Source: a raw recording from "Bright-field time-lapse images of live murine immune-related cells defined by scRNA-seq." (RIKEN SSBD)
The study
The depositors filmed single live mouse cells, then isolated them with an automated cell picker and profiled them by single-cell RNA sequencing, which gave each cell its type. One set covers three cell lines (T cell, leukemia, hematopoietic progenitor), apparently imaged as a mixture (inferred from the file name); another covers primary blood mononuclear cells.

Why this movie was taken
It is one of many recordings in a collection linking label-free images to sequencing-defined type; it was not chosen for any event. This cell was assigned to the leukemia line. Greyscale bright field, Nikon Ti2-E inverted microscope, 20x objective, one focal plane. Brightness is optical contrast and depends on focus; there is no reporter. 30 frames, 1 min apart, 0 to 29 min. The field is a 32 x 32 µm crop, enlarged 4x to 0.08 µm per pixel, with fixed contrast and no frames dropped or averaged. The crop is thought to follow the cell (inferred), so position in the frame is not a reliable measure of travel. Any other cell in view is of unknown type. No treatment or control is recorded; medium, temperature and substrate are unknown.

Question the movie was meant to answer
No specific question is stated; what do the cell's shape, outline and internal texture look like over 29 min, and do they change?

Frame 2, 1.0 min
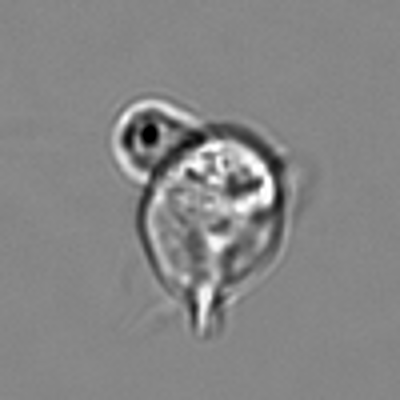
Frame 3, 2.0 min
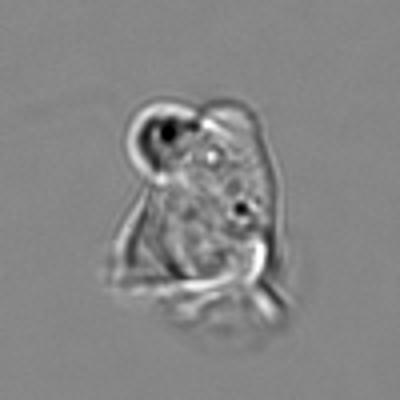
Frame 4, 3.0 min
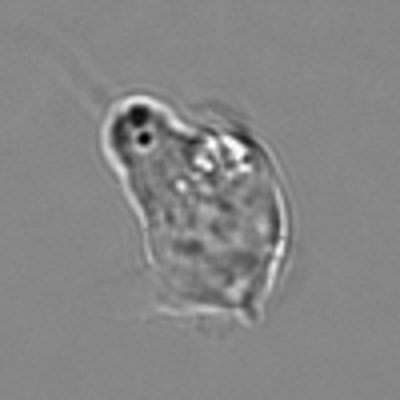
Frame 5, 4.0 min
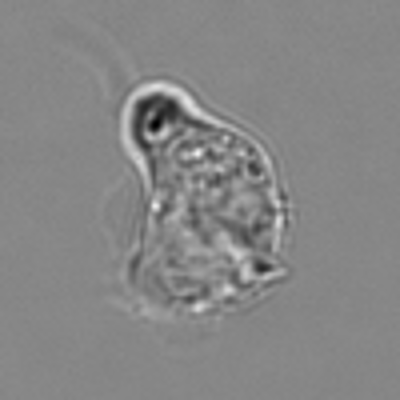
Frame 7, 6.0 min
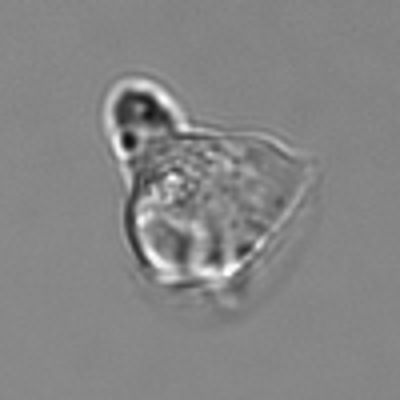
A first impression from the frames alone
Spread-and-fold cycle at the front, possibly recurring every 3-4 min. Seen: the broad thin margin repeatedly gathers into a narrow ridge, spike or folded tail and then re-spreads. Gathered forms stand out at about 1, 5, 8, 11-12, 16-17, 20, 22-23 and 25-26 min. Fans, sheets or clear skirts stand out at about 2-4, 6-7, 9-10, 14, 18-19, 24 and 27 min. Known: excitable actin networks and actin-myosin feedback can give oscillating protrusion in other motile cells. Inference: this cell may run a loose relaxation cycle in which a sheet grows, loses adhesion or actin support, buckles and is replaced, instead of making unrelated ruffles. The notes treat each collapse singly and do not ask about timing. The events were picked by eye, several are ambiguous, and 1-min sampling gives only 3-4 points per supposed cycle.

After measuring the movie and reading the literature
Leukemia cell's sheets fold repeatedly, without demonstrated rhythm
A mouse leukemia cell keeps switching between thin sheets and gathered spikes, but at one picture a minute the proposed 3-4 minute rhythm could not be shown, and sheets collapsing into thin strands are already published for another white-blood-cell line.

What could not be tested comes first: one frame a minute cannot time structures that may live about a minute, and no actin or adhesion marker exists. The proposed relaxation cycle, with loss of adhesion and buckling, remains untested as a mechanism. Its predicted regularity was tested and not shown.

The cell carries a dark knob and a restless thin margin. Two forms are real in this one cell. In frames shuffled and rotated before scoring, spikes scored 1.58 in the reader's gathered frames and 0.58 in its spread ones (p=0.0007), with sheets reversed. I had already seen the movie, so this is only semi-blind. At least mild forms of both coexist in 17 of 30 frames, so the phases are not clean. After about 13 minutes the knob is absorbed and sheets arise on other sides.

The 3-4 minute recurrence is what chance would give. The 12 gathered frames form 8 groups, against 7.6 when shuffled, and random placement alone gives a mean spacing of 4.0 minutes. My seven dominant spikes have intervals of 7, 4, 4, 1, 3 and 5 minutes, no more regular than random (P=0.12). None of six shape and contrast traces shows a 3-4 minute component above autoregressive noise.

Some results lean the other way. The reader's intervals are rather even (P about 0.05). Circularity dips at a two-minute lag, and 4-6 minute components appear in circularity here and in area in one other leukemia cell; neither survives family-wise correction, and the first depends on segmentation. A rhythm equal in strength to the noise would be missed about a third of the time. A weak rhythm is therefore not excluded.

The data form matters. In this cell, outline overlap exceeds shuffled order at one minute but not at two, so events may be skipped or aliased. A single focal plane can make a tilted sheet look like a ridge. The re-centred crop hides travel, but cannot by itself create sheets or spikes. No averaging was applied according to the record.

Sheets and spikes recur clearly in 2 of 5 other movies, both leukemia; a third leukemia cell has only small tufts. The progenitor shows none clearly, and the T-cell movie may contain two cells. With so few cells, this says nothing about cell type.

The nearest opened paper, PMC5614560, reports HL-60 sheets living about 60 seconds, about three quarters ending in a tangle of linear structures. What is left as new is only another cell line. The record reports no such dynamics. Verdict: a real but ordinary behaviour, without a demonstrated rhythm.

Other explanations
(1) Noisy relaxation cycle of about 4-6 min, about 8%. For: circularity in the main cell (P=0.02) and area in plate2_32 (P=0.03-0.045). Against: family-wise P 0.08 and 0.175, different features in the two cells, absent in plate9_18 (0.735), segmentation-dependent, no match in semi-blind spike scores.
(2) Aliasing of a faster regular cycle, about 7%. For: published lifetime of about 60 s equals the frame interval. Cannot be tested at 1-min sampling.
(3) Rounding, tilting or focus change alters how a sheet projects in one focal plane, about 10% as main cause, and probably contributory. For: strong-rim frames at 0, 1, 16, 17 min. Against: contrast does not differ between classes (p=0.29).
(4) Observer grouping is a separate question about the stated period: 12 labels among 30 frames, with neighbours merged, give a mean spacing of 4.0 min by chance, which suffices for '3-4 min'.

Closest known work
Nearest: PMC5614560 (passages opened): HL-60 cells make thin free lamellar sheets and rosettes, lifespan about 60 s, about 75% vanishing by collapse into a tangle of linear structures resembling filopodia; similar sheets in Jurkat T cells by SEM. Same: sheets ending in linear forms in a white-cell line. Differs: human cells, chemoattractant, fast 3D fluorescence; no 3-4 min cycle in the passages read. Left as new: only the occurrence in one more (mouse leukemia) line, without mechanism.
PMC3914813 (passages opened): excitable model of transient lamellipodia, 30 s to many minutes; noise can make repeats irregular or nearly regular. Differs: fitted to adherent epithelial cells with cycles of about 10 min.
PMC6705860 (passages opened): microglial ruffles fold back about every 6 s, dorsal waves about 2 min. Differs: cell type and fast sampling.
PMC9033267 and PMC3995717: abstract openings only, not opened.

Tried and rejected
Automatic narrow-process area as spike detector: higher in spread frames, rejected. Circularity rhythm: not robust over six segmentations. The 4-6 min window was chosen after seeing the circularity result, so its P values are optimistic. The tests of movies other than main also gave slow-trend results: lag-3/4 P 0.02 for thin area in plate9_18 and plate16_50, with 15-min peaks, not a 3-4 min rhythm; in plate10_58 permutation P 0.03 at 4-6 min vanished against autoregressive noise (0.43). Debris at 11 min contaminated the first mask and was removed for later tests. plate9_18 touches the crop edge in 14 frames and plate10_58 has a background shadow in frame 1, so these comparisons are weaker. The T-cell movie shows a round body inside a surrounding skirt, possibly two cells, so it is a poor negative control. Process angle was not used: at 4 min it caught the retraction thread. Last literature search refused.

